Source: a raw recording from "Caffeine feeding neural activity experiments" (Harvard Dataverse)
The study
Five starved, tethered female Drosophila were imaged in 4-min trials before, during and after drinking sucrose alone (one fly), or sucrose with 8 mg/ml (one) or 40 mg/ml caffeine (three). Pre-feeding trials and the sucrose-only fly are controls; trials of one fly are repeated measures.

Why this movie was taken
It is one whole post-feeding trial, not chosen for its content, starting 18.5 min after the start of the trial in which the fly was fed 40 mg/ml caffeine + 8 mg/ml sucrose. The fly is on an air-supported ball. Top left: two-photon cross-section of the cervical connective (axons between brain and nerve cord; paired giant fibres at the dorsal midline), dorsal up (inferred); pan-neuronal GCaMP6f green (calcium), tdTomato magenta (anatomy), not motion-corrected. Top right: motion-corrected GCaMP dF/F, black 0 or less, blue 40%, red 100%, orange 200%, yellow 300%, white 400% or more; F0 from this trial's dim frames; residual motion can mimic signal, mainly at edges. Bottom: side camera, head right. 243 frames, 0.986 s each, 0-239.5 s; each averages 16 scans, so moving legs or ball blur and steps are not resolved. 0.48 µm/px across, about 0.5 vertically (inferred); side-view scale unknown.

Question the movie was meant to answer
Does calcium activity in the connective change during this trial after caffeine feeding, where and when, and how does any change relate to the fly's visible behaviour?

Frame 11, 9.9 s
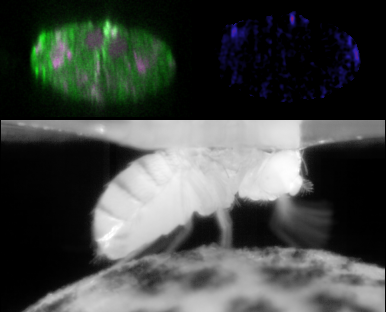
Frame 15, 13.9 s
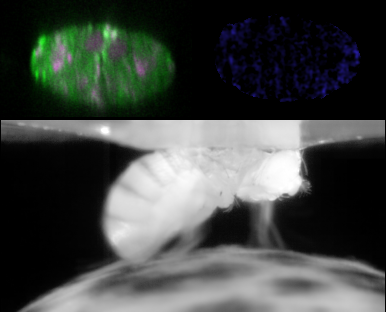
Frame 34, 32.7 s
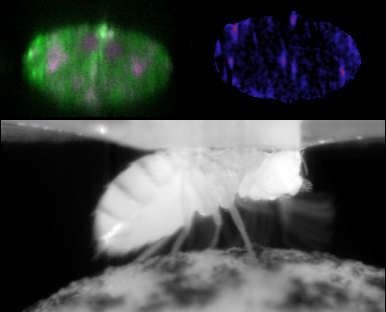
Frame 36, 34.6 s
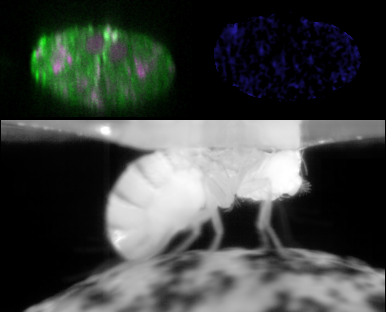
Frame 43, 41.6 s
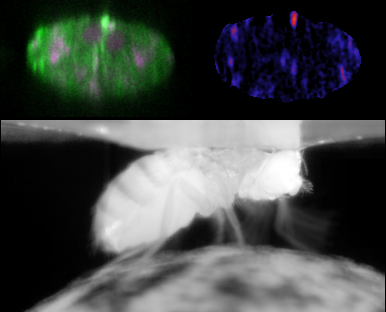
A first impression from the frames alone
A one-sided, crossed pair of axon sites fires together in ten bursts. Seen: whenever the second midline site bursts (4.0, 11.9, 44.5, 59.4, 82.1, 101.9, 109.9, 140.5, 187.0 and 193.0 s), one spot on the far lateral edge rises with it. At 101.9 s these sites and the first midline site are almost the only signal in the cable, the connective barely shifts, and the edge reaches nearly 300%. The edge spot lies across the midline from the second site, and no mirror-image partner joins at 101.9 s. Inference: two axons may share one input, or one neuron may cross this section twice. A strictly unilateral, action-independent burst is unexpected for a bilateral motor command.

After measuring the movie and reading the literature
Midline neck axons burst together with edge axons
In one recording of a fly's neck nerve cable, spots at the top midline flashed together with a spot on the right edge in ten bursts, seven of which probably also involved the left edge, and broadly similar joint flashes occurred in two other flies that had not been fed caffeine.

Not testable here: full-rate lag, axon identity and this fly's pre-feeding trials. One test went against my reading: in the usual bursts the left edge does not stand out in the simple green/tdTomato ratio (0 of 7 above the 95th percentile).

The neck connective carries axons between brain and nerve cord. The first reader proposed that one midline site and one edge site on the far side fire together ten times, strictly one-sided.

The co-firing is real. The right edge rose in 10 of 10 listed bursts, in dF/F, raw green and the green/tdTomato ratio, and again after local registration on tdTomato with the spot chosen from other bursts (z 4.2-16). Shift steps were ordinary.

The description needs correcting. The 'second site' is at least two. In seven bursts the midline signal sits at x=283-284 (six profiled). At 101.6, about 187 and 193 s it lies at 286-295 while the usual site is nearly silent. Only 101.6 s is a clean example. The usual bursts are probably not one-sided: a left-edge spot passes in 7 of 7 in dF/F and raw green and in 0 of 3 of the others. With tdTomato regressed out it scores z 2.5-4.2 in 7 of 7 and about zero or below in the other three. Because tdTomato also rises 7-24% there and the ratio fails, this is probable rather than shown. The left looks faint partly because it rests three times brighter. 'Crossed' is weakly grounded, since the site lies near the section's centre.

I favour several axons with common drive. That is inference. The right edge sometimes leads, and the right-only pattern is loose: its midline site also peaked without the edge at frames 166 and 234.

Could processing produce this? Averaging to about 1 s hides lags and can make sequential events look simultaneous. The right spot sits on the dF/F mask margin and vanishes with erosion, but raw green retains it. Fixed F0 exaggerates the one-sidedness. Neighbouring midline axons are not fully resolved.

A broadly similar motif occurs in two unfed baselines of other flies: 16 of 19 and 8 of 11 dorsal peaks had a lateral partner, the second with a lenient threshold. So caffeine is not required, though these may be different axons. No consistent action accompanied the bursts.

The source paper's passages mention no such co-firing. The nearest work opened, PMC9605690, places rest-encoding descending axons near the giant fibres and at the lateral extremities. What remains new is this fly's burst-by-burst combination: a modest case of a known kind.

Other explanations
(a) One-sided crossed pair, or one neuron crossing twice. For: 3/10 bursts show right edge only; the left edge fails the simple ratio test 7/7. Against: left passes dF/F, raw green and tdTomato regression 7/7; ML nearly silent in the 3 one-sided bursts; ML:R ratio and timing vary. 15%.
(b) Motion or mask-edge artefact. For: R on the mask margin; tdTomato rises 4-51% at R; raw green-red correlation 0.75. Against, for R: 10/10 after tdTomato normalisation, ordinary shift steps. About 4% for R; about 20% for the left-edge rise.
(c) Shared behavioural drive, compatible with the best explanation. For: 5 of 7 A bursts above the 70th or near-70th percentile of ball stillness (69-97), mean 73rd, p=0.03 uncorrected; rest-encoding axons are reported near the giant fibres and at lateral extremities. Against: frames 5 and 84 are at the 52nd and 28th percentile; bursts span grooming, still forelegs and hindleg movement; in fly 2 the dorsal site correlates with movement, r=0.64. About 30%.
(d) Caffeine effect. Against: motif in 2 unfed flies. This fly's own pre-feeding trial could not be tested. 5%.

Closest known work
Nearest: PMC9605690 (Aymanns 2022; passages opened): descending-neuron recordings in the same cross-section; rest-encoding axons lie medially near the giant fibres and at the lateral extremities. Same: plane and midline-plus-edge layout. Differs: descending axons only; no sparse burst ensemble described in the passages read. Left as new: the particular burst-by-burst co-activation of midline and edge sites, in two patterns.
PMC6197219 (Chen 2018; passages opened): left/right dorsal moonwalker ascending axons r=0.96, MDNs 0.93, DNa01 0.53; dorsal pair events accompany leg push-down. Same: discrete synchronous bilateral axon events. Differs: identified pairs, not midline plus edge.
PMC10076225 (Chen 2023; passages opened): ascending pairs synchronous with bilateral, asynchronous with unilateral, nerve-cord innervation. Differs: sparse driver lines.
PMC12222017 (2025 neck connectome; passages opened): stereotyped neuron positions, left-right matching; no activity.
PMC9411199: source, passages opened, above.

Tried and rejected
Failed or adverse tests first. Left edge, simple green/tdTomato ratio: 0/7 above the 95th percentile; repeated on a tight locally registered spot, still 81st-93rd. Right edge, eroded mask: signal lost from dF/F. MR-R: MR peaked without R at frames 166 and 234. M3 as a regular member: 1/7 in raw green, dropped. My earlier statement that green rises at least 4 times tdTomato at R was wrong: 94% against 26% at frame 112 is 3.6 times.
Behaviour: correlations with ball sharpness, frame motion and a proboscis box were weak here (|r| up to 0.19) and of different sign in fly 2; extended proboscis in low-caffeine fly 1 bursts gave a box r of only 0.18.
Could not be run: full-rate lag, this fly's pre-feeding trials, connectome tracing. dF/F is decoded from the colour map and approximate.

